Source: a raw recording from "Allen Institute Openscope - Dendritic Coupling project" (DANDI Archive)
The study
Awake, head-fixed mice, free to run on a wheel, view Gabor-patch sequences or natural movies whose familiar patterns are sometimes violated. Two depths of visual cortex are imaged at once to ask whether coupling between apical dendrites and somata depends on how well input matches predictions.

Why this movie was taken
It is one of many recordings, not chosen for its content and possibly uneventful. Female mouse 641331 (Rbp4-Cre;Camk2a-tTA;Ai93, 182 days), anteromedial visual area; two-photon GCaMP6f in layer 5 pyramidal neurons, brighter when calcium rises. Left: nominal 15 µm, aimed at apical dendrites. Right: nominal 360 µm, aimed at cell bodies. Bright cells can ghost at the same spot in the other panel. Clip 0 to 39.56 s, 135 frames, about 0.3 s apart; scale not recorded. Gabor sequences throughout ('fixed' block: four 0.3 s images, 0.3 s blank, every 1.5 s); surprise sequences 7.8-13.5 and 28.8-33.1 s. Mean running speed 0-1 cm/s until about 36 s, then 15 and 34 cm/s in the last two 2 s bins. Motion-corrected by the authors; two raw frames averaged, spatially smoothed, 3-frame running mean, so fast events are blurred. Contrast is fixed but separate per panel; bleaching not corrected.

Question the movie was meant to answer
Does activity in either plane change over time, with surprise sequences or running, and do the two planes change together?

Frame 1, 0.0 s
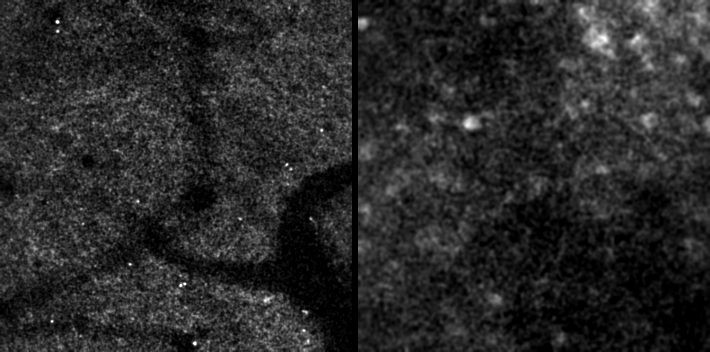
Layer 5 pyramidal neurons span almost the whole cortical depth: each soma sits deep, and its apical trunk climbs to a tuft just under the pia. Feedforward and local input arrives mainly near the soma, while feedback from other areas reaches the tuft, where it can trigger dendritic calcium spikes that, in other studies, favour burst firing. The experiment asks whether a violated Gabor sequence, or running, shifts calcium in the tuft layer, the soma layer, or both. GCaMP6f reports that calcium, rising within tens to hundreds of milliseconds of spiking and decaying more slowly.

At this moment the mouse is nearly still and viewing expected sequences. The superficial plane holds a fine, even haze of thin processes, probably mostly tuft dendrites too small to separate, interrupted by unlabelled branching channels that are most likely pial or penetrating vessels. Its scattered pinpoints could be dendrite cross-sections, autofluorescent deposits or noise. In the deep plane only a few cell-sized bodies stand out from dim neuropil, including one with a fainter centre, as expected when GCaMP stays out of the nucleus. Activity therefore looks sparse, though one frame cannot separate a firing cell from one with high baseline indicator.

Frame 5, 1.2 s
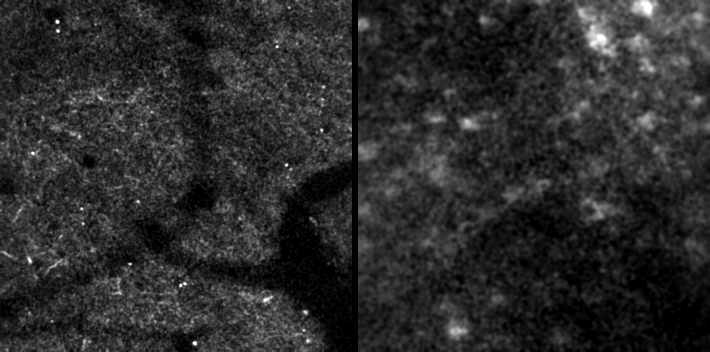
Both planes gain activity near the end of this interval. In the tuft layer, several thin, branching processes rise out of the haze almost together by 1.2 s, mostly beside the vessel at lower left, while pinpoints and vessel outlines hold still, arguing against a focus shift. Their near-synchrony suggests calcium entering connected branches of one or a few tufts, through back-propagating spikes or a dendritic calcium spike; layer 1 axons are also possible. A horizontal strand at upper left brightens at the same time.

Among the deep cells, one near the upper edge brightens from about 0.6 s, and another near the lower edge and a soft-edged left-central patch by 1.2 s, probably after spiking. The soma that stood out at the start dims gradually. Beneath these sparse events, the diffuse haze of both planes rises together by nearly a tenth, suggesting many small processes gain calcium at once. All this happens during expected sequences with the mouse almost still, so neither surprise nor running is required. Similar timing alone cannot tie these tufts to those somata.

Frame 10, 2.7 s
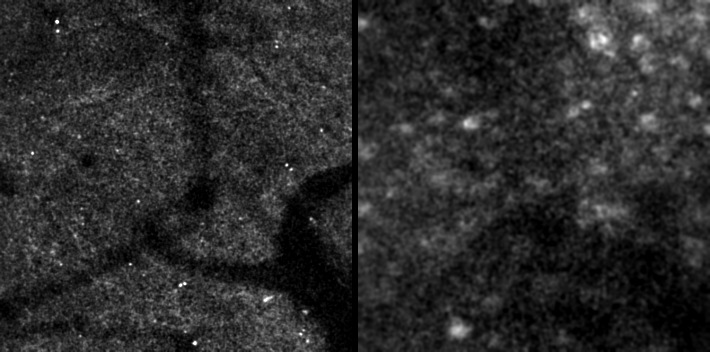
The tuft events and the deep responses peak and subside, still during expected sequences with the mouse almost still. The lower-left branches stay bright together through about 1.8 s, weaken by 2.1 s and are nearly lost by 2.4 s, fitting brief calcium entry followed by clearance. The lower soma climbs to its maximum around 1.8 to 2.1 s and still holds about half of it at 2.7 s. If those branches belong to this cell, its slower fall could reflect continued spiking or slower clearance from a larger volume; in V1, tuft calcium rises and decays faster than somatic calcium (PMC6974354).

A second pair shows the same order: the upper-left strand peaks near 1.5 s and is gone by 2.1 s, while the left-central patch peaks near 1.8 s and fades by 2.4 s. One coincidence each cannot establish a link. The haze of both planes also peaks at 1.5 to 1.8 s and falls back. Some pinpoints and cell outlines change after 1.8 s, so a small depth shift may exaggerate the losses, and the upper-edge soma's dimming is ambiguous.

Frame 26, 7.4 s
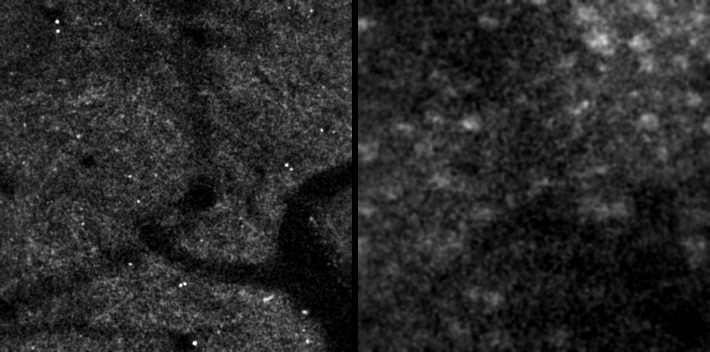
The deep neurons appear to take turns: activity passes between small subsets while expected Gabors continue and the mouse stays almost still. The first lower soma is nearly back to background by 4.1 s. A broad patch right of centre is brightest near 3.2 s; its left part then fades while its right part stays bright to about 5.9 s, so it probably contains more than one cell. The left-central patch fires again at 3.8 s, and the upper-left strand in the tuft layer rises with it, as both did at 1.5 to 1.8 s. A different lower soma, just up and to the right of the first, is bright at 5.9 s and falls steeply by 6.5 s, fitting a short spike burst and GCaMP6f's fast decay.

Thin lower tuft-layer processes light at 5.6 to 6.2 s, together with that second lower soma but beside its spot; one coincidence cannot prove shared identity. Short branches elsewhere in the lower tuft layer appear at 3.2 to 4.1 s. The haze of both planes swells near 3.5 s and sinks by about 5 s, a shared rise of roughly a tenth before any surprise.

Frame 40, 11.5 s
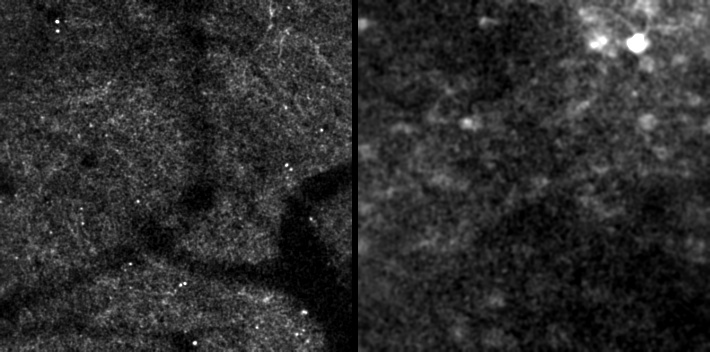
A deep pyramidal neuron fires strongly at the end of this interval, and tuft-layer branches light up with it. Between 10.9 and 11.5 s one upper-right soma jumps from dim to saturated, while thin processes around it become visible, so calcium has probably entered its dendrites during a spike burst. By the same frame, fine branches appear in the superficial plane, roughly above that soma. They do not copy its round outline, which argues against simple ghosting. They may be its own tuft, invaded by back-propagating spikes or firing a dendritic calcium spike, but the connecting trunk is unseen.

A second pairing is stronger because it repeats. The left-central patch rises from 8.0 s, peaks near 8.6 s and fades by 9.4 s, and the upper-left tuft strands rise and fall with it for the third time, so they probably belong to the same neuron. Its onset follows the start of surprise at 7.8 s, but the pair also fired twice during expected Gabors. An upper-right cell at 9.4 s and two lower cells at 10.0 s respond briefly, and the burst comes over 3 s after surprise onset, so no surprise response can be established.

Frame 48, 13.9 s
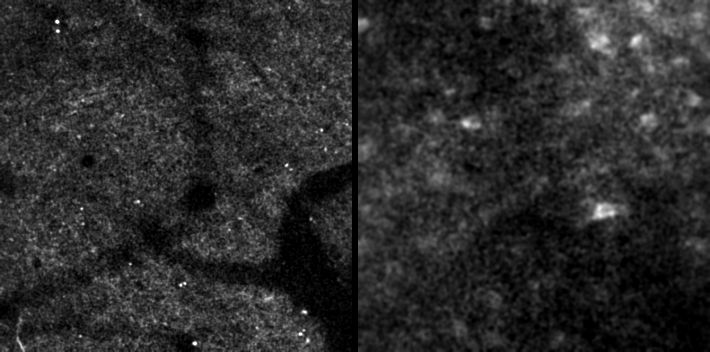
The upper-right pyramidal neuron ends its burst and clears its calcium, and activity passes to other cells. Its soma stays saturated to about 12.4 s, then dims over the next second to a modest glow. The overlying tuft branches peak at 11.5 to 11.8 s, weaken at 12.1 s and are nearly gone by 12.4 s, while the soma is still at its maximum. If they belong to this cell, its tuft stopped gaining calcium or cleared it sooner than the soma did, consistent with the faster tuft kinetics reported in V1 (PMC6974354). Vessels in the tuft layer sharpen at the same time, so a depth shift may exaggerate the loss.

The left-central patch fires again at 12.1 to 12.4 s together with the upper-left tuft strands, their fourth joint event. A right-edge cell is bright at 12.1 to 12.7 s and mostly fades by 13.0 s. An elongated deep cell or cluster right of centre then rises by 13.6 to 13.9 s, as does a thin lower-left tuft process, but these two are far apart laterally. Surprise sequences ended at 13.5 s, too close to these blurred onsets to assign a cause.

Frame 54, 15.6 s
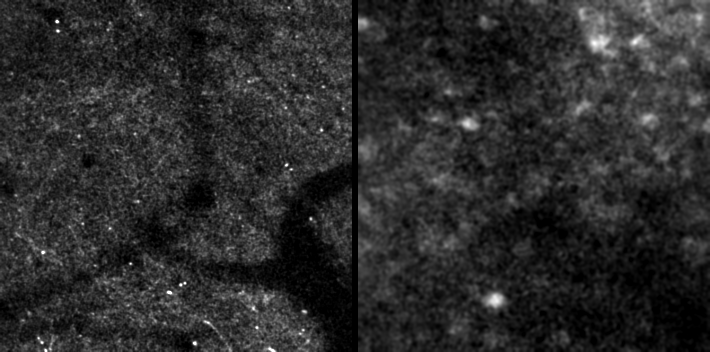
One deep neuron goes quiet as another becomes active, now that expected Gabors have returned and the mouse is still nearly motionless. The elongated cell or cluster right of centre holds its calcium to 14.2 s, dims sharply at 14.5 s and is gone by 14.8 s, while the lower-left tuft process fades alongside it. An upper-left cell glows only from about 14.2 to 14.8 s.

The lower soma that fired at 5.9 s rises in two steps. It climbs from 14.5 to about 15.1 s, dips slightly, and jumps again at 15.6 s while the steady soma above barely changes, which fits renewed spiking. The same lower tuft-layer processes that lit with it at 5.9 s follow both steps: they brighten from 14.5 to 15.1 s, weaken at 15.4 s and rise further at 15.6 s. They lie beside the soma's position rather than copying its outline, and a focus change alone would not be expected to reproduce the dip, so they are plausibly part of its tuft. New pinpoints nevertheless suggest some depth movement.

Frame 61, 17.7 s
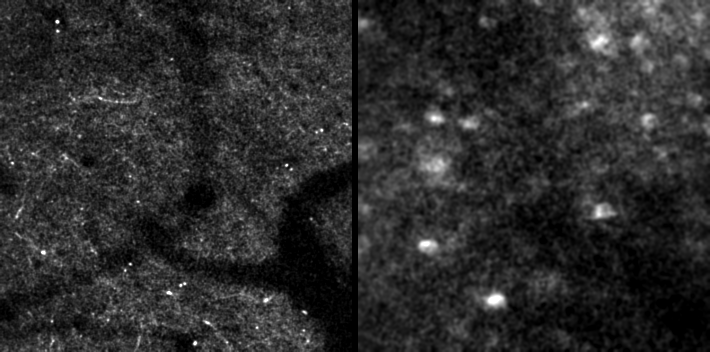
Activity in the deep plane comes in two small waves, the second recruiting several scattered neurons almost together. First the lower soma and an upper-right soma peak around 15.9 to 16.2 s, with a smaller response in the left-central patch, and a right-side cell brightens by 16.2 to 16.5 s; the lower soma has fallen to about half by 17.1 s. From 17.4 to 17.7 s an upper-left cell, the left-central patch, a lower-left soma and a right-of-centre cell rise, and the lower soma brightens again. The lower soma's two rises start about 2 s apart, longer than the 1.5 s Gabor cycle, so they give no sign of locking to it.

The tuft layer follows two of these cells. The lower processes fade by 16.5 s, ahead of the lower soma, and return more strongly than before at 17.7 s as it rises again. The upper-left strands lift weakly near 16.2 s and brightly at 17.7 s with the left-central patch, as in its earlier events. Such repeated, matched timing suggests tufts of those two neurons, although the trunks are unseen. Neither surprise nor running accompanies this.

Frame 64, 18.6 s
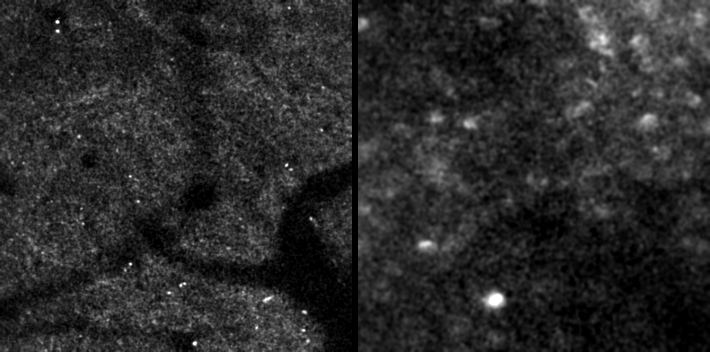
The second wave of activity ends as its cells clear calcium at different times, while the lower soma stays active. The upper-left and right-of-centre somata peak at 18.0 s and fall steeply by 18.6 s; the left-central patch fades with them. The lower-left soma peaks around 18.0 to 18.3 s and drops only at 18.6 s. Declines this fast suit GCaMP6f after spiking stops. The lower soma remains saturated, barely changing, probably from continued firing or a larger calcium load.

The paired tuft branches fade first. The upper-left strands are bright at 18.0 s, halved by 18.3 s and lost by 18.6 s, when the left-central patch still holds about a third of its peak. The lower processes stay bright through 18.3 s and nearly vanish by 18.6 s while the lower soma is close to its maximum. Tufts also faded first at 2.4 and 12.4 s, consistent with the faster decay of tuft calcium than somatic calcium reported in V1 (PMC6974354), though weak signals reach the haze sooner. The steady soma beside the upper-left cell changes little, favouring real decay over a focus shift. Expected Gabors and stillness continue.

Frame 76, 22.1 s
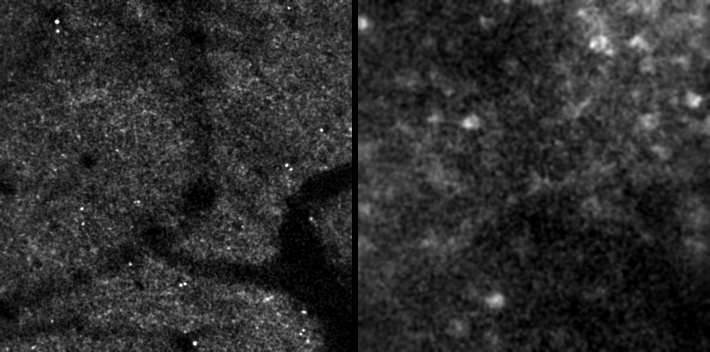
The deep population returns close to baseline, then a few of the same neurons fire again weakly. The lower soma finally clears its load, falling from saturation at 18.6 s to a faint body by 19.8 to 20.4 s, a speed that suits GCaMP6f once spiking has slowed or stopped. It partly recovers from 21.0 s, peaking near 21.6 s, when a dimmer neighbour has appeared beside it, and stays moderately bright to 22.1 s. The lower-left soma is lost by 19.2 s, returns briefly around 21.0 s and fades by 21.6 s.

The tuft layer shows no striking branch event, but the lower processes paired with the lower soma rise faintly at 21.0 to 21.6 s as it recovers. A weak tuft signal with a weak somatic one fits the known loss of smaller calcium signals between soma and tuft (PMC6974354). At 22.1 s a right-edge cell brightens, probably by spiking, though sharper vessels and neighbouring somata suggest a small depth shift contributes. The haze of both planes also lifts at about 22 s. Expected Gabors and stillness continue.

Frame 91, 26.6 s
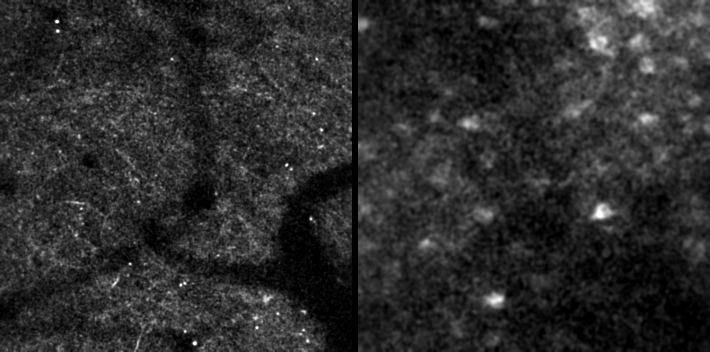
Activity passes between deep neurons again, with tuft branches joining several of them. An upper-right soma brightens by 22.7 to 23.0 s, stays high to about 25.1 s and then dims, while fine oblique processes over the same part of the tuft layer emerge from 23.0 s, are clearest at 23.9 to 24.5 s and fade by 25.4 s. They could be its tuft, but they were silent when that soma peaked near 16 s, so layer 1 axons or dendrites of other cells are as likely. Another upper-right cell is bright only around 25.1 to 25.7 s.

The lower soma clears to a faint body by 24.2 s, then fires strongly by 25.1 s and stays loaded; the lower processes that lit with it earlier light again at 25.1 to 25.7 s, strengthening that pairing. A right-of-centre soma fills gradually and jumps at 26.3 to 26.6 s, with short tuft-layer branches radiating around the spot above it. Centre-left and lower-left cells and scattered left tuft branches rise at the same time. Expected Gabors and stillness persist, so neither surprise nor running is needed.

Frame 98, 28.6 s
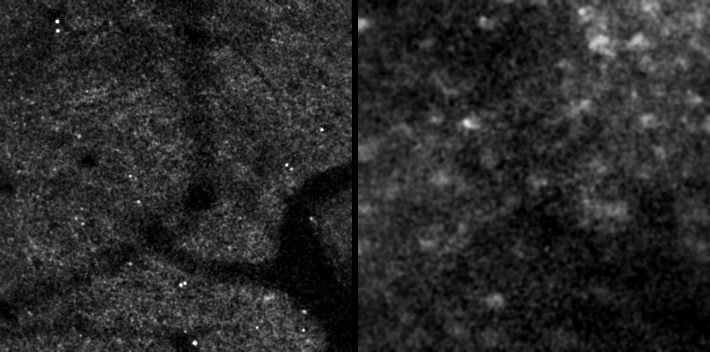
The scattered wave of activity ends, leaving both planes quiet just before the second surprise block. The right-of-centre soma is still bright at 26.9 s, has dimmed by 27.2 s and is gone by 27.8 s, while the centre-left and lower-left cells also fade. The lower soma holds its load through 27.2 s, then drops by 27.8 s to a weak glow, probably because spiking slowed and calcium was cleared. The tuft branches weaken over the same second, the lowest first, but this overlap cannot assign them to those somata.

Depth drift probably contributes: by 27.8 s a deep ring-shaped cell loses its outline and the steady upper-left soma shows a darker nucleus. That soma stays bright, however, so the steep falls elsewhere probably include real decay. Fine upper-left tuft processes appear around 27.8 to 28.0 s and soon fade. A broad, dim patch replaces the right-of-centre soma by 28.3 s, perhaps overlapping neurites or an out-of-focus cell. Surprise sequences start at 28.8 s, so they cannot explain these changes.

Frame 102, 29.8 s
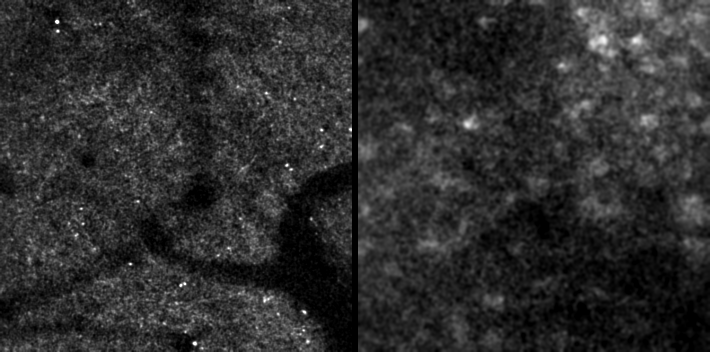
The first surprise sequence coincides with only a modest rise of the diffuse haze in both planes, about a twelfth by 29.8 s and no larger than the swells seen during expected Gabors. Many small processes may gain calcium together, but nothing marks it as a surprise signal. Among resolved deep cells, only a broad, soft-edged body near the right edge fills clearly, building from about 29.2 s to 29.8 s, which suits a neuron spiking partly out of focus. A much smaller spot near the upper cells appears by 29.5 s, perhaps a dendrite cut in cross-section. Meanwhile the weak lower soma fades a little further, and the steady upper-left soma barely changes.

In the tuft layer, a short oblique process right of the upright vessel emerges at 29.2 to 29.5 s and weakens by 29.8 s; it does not lie over the right-edge body. Many pinpoints appear and the lower-left vessel sharpens from 29.2 s, so depth drift could contribute. Surprise began at 28.8 s, but where in the sequence the violation falls is not given.

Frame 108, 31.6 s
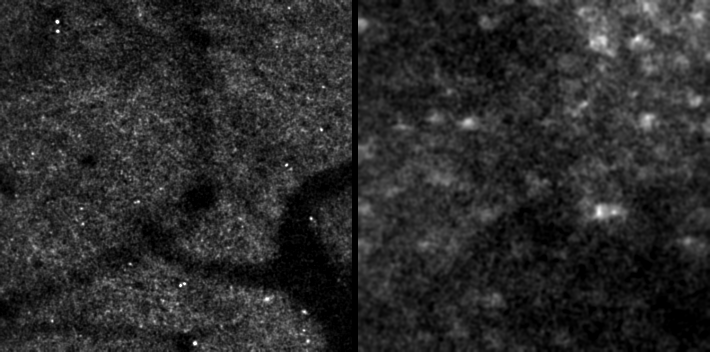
A small group of upper-right neurons fires together during the surprise block, then an elongated cell or cluster right of centre takes over. A corner soma, one just below the steady upper cells and a right-edge soma rise by 30.1 s, peak around 30.4 to 30.7 s and decline from 31.0 s, the second fastest, fitting brief spiking and GCaMP6f decay. The elongated cell becomes more defined from 30.4 s, then jumps at 31.6 s, too abruptly for slow drift alone.

The broad right-edge body disappears by 30.7 s as other somata grow compact and superficial pinpoints vanish. This suggests the focus shifted back, so its earlier filling may have been partly focus rather than spiking.

Two faint tuft-layer processes, beside the upright vessel and near its lower end, appear at 31.0 to 31.3 s and are mostly lost by 31.6 s. They follow the upper-right peaks, precede the elongated cell's jump and overlie neither. The mouse remains still, but such local waves also occurred during expected Gabors.

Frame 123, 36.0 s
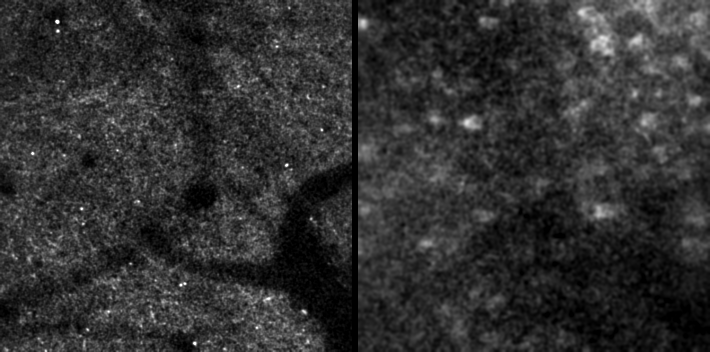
The tuft layer produces its most widespread branching event so far, with no deep soma rising beneath it. Thin processes light up together by 34.0 s between the lower-right vessels, below them, beyond the large vessel and near the upper edge; they peak at 34.2 s and are nearly lost by 34.8 s. Main vessels and persistent pinpoints hold, favouring calcium entry over refocusing. In V1, tuft branches of one neuron usually fire together and tuft events almost always accompany somatic ones (PMC6974354), so somata outside the deep plane or field are the likelier source; a local dendritic calcium spike or layer 1 axons remain possible.

The elongated deep cell below some branches peaks near 32.5 s and shows only a small bump at 34.2 s. The neighbour left of the steady upper-left soma peaks at 34.0 s, almost in time with the tufts but far from them laterally, and fades by 34.8 s. The event follows the end of the surprise block by about a second, too loosely to assign a cause.

From 35.4 to 36.0 s the haze of both planes climbs steeply, by about 14% in the tuft layer and 23% in the deep plane above its 35.1 s level, while the mouse is still recorded as nearly motionless.

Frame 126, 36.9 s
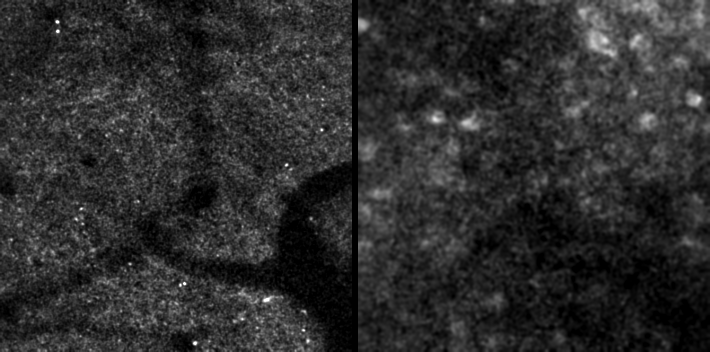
The layer 5 network reaches its broadest shared rise as running probably begins (the 36-38 s bin averages 15 cm/s). The haze of both planes peaks together at 36.3 s, above every earlier swell, and gives back roughly half of the rise by 36.9 s. The climb began near 35.4 s, before the running bin, so it may reflect a rise in arousal or preparatory movement rather than running speed itself; in other work noradrenergic axons become active before pupil dilation (PMC5105162). Autofluorescent-like pinpoints dim slightly instead of brightening, so a change in illumination is unlikely, but leakage of superficial light into the deep plane cannot be excluded.

Resolved cells are mixed. The neighbour left of the steady upper-left soma fills by 36.6 s and holds, and a right-edge soma brightens from about 36.3 s, both plausibly after spiking, while the elongated cell right of centre fades from 36.3 s and loses its body by 36.6 s. The tuft layer shows no new branching event. Several pinpoints vanish and round vessel profiles change outline, so depth movement probably contributes to individual gains and losses.

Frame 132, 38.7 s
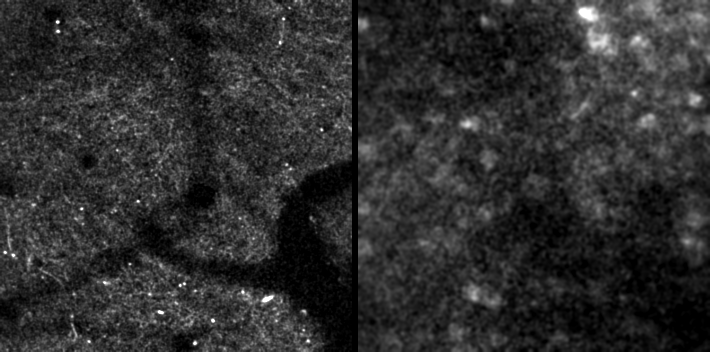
As the mouse runs fast (34 cm/s on average after 38 s), layer 5 activity still passes between small subsets, and both planes gain local signal at the end. The haze settles below its 36.3 s peak but stays above its level before running, then lifts again at 38.7 s. The neighbour left of the steady upper-left soma clears its calcium by 37.8 s, while an upper-right cell peaks around 37.5 to 37.8 s and dims. Just above it, an upper-edge soma jumps to saturation only at 38.7 s, abruptly enough to suggest a spike burst. Of two adjoining lower somata, the right one fills from about 37.5 s and passes its peak near 38.1 s, while the left rises from 38.1 s and is brightest at 38.7 s.

In the tuft layer, several thin branches near the lower-left vessel become distinct together at 38.7 s, probably through calcium entry. They do not lie over the bursting upper-edge soma, so their synchrony suggests separate cells, perhaps sharing drive. New pinpoints persist from 37.8 s and the tuft-layer pattern drifts steadily from its usual form, so depth movement contributes. Running could favour this activity, but similar events occurred at rest.

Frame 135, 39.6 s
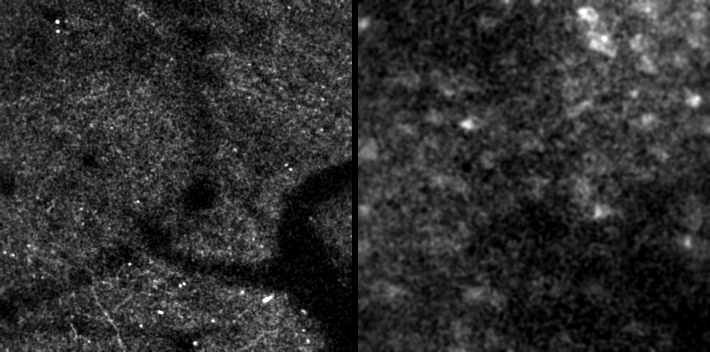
Layer 5 activity moves to new subsets in both planes as the clip ends with the mouse running fast. The upper-edge soma stays saturated through 39.3 s and dims by 39.6 s as its burst probably ends. The two adjoining lower somata sink, while compact somata near the centre and right of centre appear by 39.0 s and a right-edge soma brightens, plausibly by spiking. The haze of both planes swells again, peaking near 39.3 s below its 36.3 s maximum.

In the tuft layer, the branches that lit at 38.7 s, at far left and below the lower-left vessel, peak at 39.0 s and fade by 39.6 s, while longer ones below that vessel emerge from 39.3 s. Vanishing pinpoints suggest depth movement contributes; the steady upper-left soma barely changes.

Across the clip, resolved events are brief and sparse, but two deep cells, the left-central patch and the lower soma, repeatedly fire with their own tuft-layer strands, and the haze of the two planes rises and falls together. Surprise blocks add no consistent increase. Signals are higher during running, yet it lasts too briefly, with too much likely movement, to isolate its effect.

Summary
Layer 5 pyramidal neurons receive mainly feedforward and local input near the soma and feedback in an apical tuft below the pia; back-propagating spikes and dendritic calcium spikes can couple the two. Here both compartments showed brief calcium events, passed between small, changing subsets of cells, on top of a diffuse haze that rose and fell in both planes together.

Two pairings recurred. A left-central deep patch fired near 1.8, 3.8, 8.6, 12.4, 16.4 and 18.0 s, and the same upper-left tuft strands lit each time. A lower soma fired near 5.9, 15-16, 18, 21.5 and 25.5 s with the same lower tuft processes, only faintly at 21.5 s. An upper-right soma saturated at 11.5-12.4 s with branches roughly above it, but only once. Other tuft events, including the widespread one at 34.0-34.5 s, had no deep soma beneath them. The haze reached its clip maximum in both planes at 36.3 s, and new subsets became active during running. Pinpoints and vessel outlines suggest depth drift, strongest at the end.

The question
The movie answers this partly. Activity clearly changes over time: the 11.5 s soma burst and branches, the 34.2 s tuft event and the 36.3 s haze maximum are absent at 0.0 s. Surprise shows no consistent effect: mean haze in the two blocks matches that of expected Gabors at rest, and similar swells and cell events occur in both. No 1.5 s rhythm stands out in the haze or the recurring cells. Haze is about 7% brighter during running than in expected Gabors at rest, but the steep climb began near 35.4 s, before the running bin, and running lasts under 4 s with probable movement, so its effect is unresolved. The planes do change together at two scales. The haze is strongly correlated (r = 0.86), as it was in three other recordings, although light leakage may contribute. The two recurring pairs remain correlated when their defining event is left out (r = 0.77 and 0.67, against at most 0.28 and 0.37 for time-shifted traces). Trunks are unseen, so shared identity is probable rather than proven.

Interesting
First, two deep cells repeatedly fired with their own tuft strands. Strong soma-tuft coupling is known in V1 layer 5 (PMC6974354), and these pairs suggest it in anteromedial cortex too. The strands faded earlier than the cells, consistent with faster tuft calcium kinetics, though weak signals sink into the haze sooner. Confidence in the pairing is high, in shared identity moderate; tracing trunks through a structural stack would settle it.

Second, the broad rise of both planes just before or at running onset could reflect arousal recruiting tufts, dendrites and axons together, or superficial light reaching the deep plane. Stable pinpoints did not brighten, which argues against an illumination change. Confidence is high for the rise and low for the cause; many running onsets with pupil and motion recorded, and crosstalk measured, would test it.

Third, tuft branches lit widely at 34.2 s without a deep soma beneath them. A local dendritic calcium spike is possible, but tuft events without somatic ones are rare in V1 (1.4%; PMC6974354), so somata outside the imaged plane are more likely. Confidence in that cause is low to moderate; fast volumetric imaging of sparsely labelled cells would separate these.

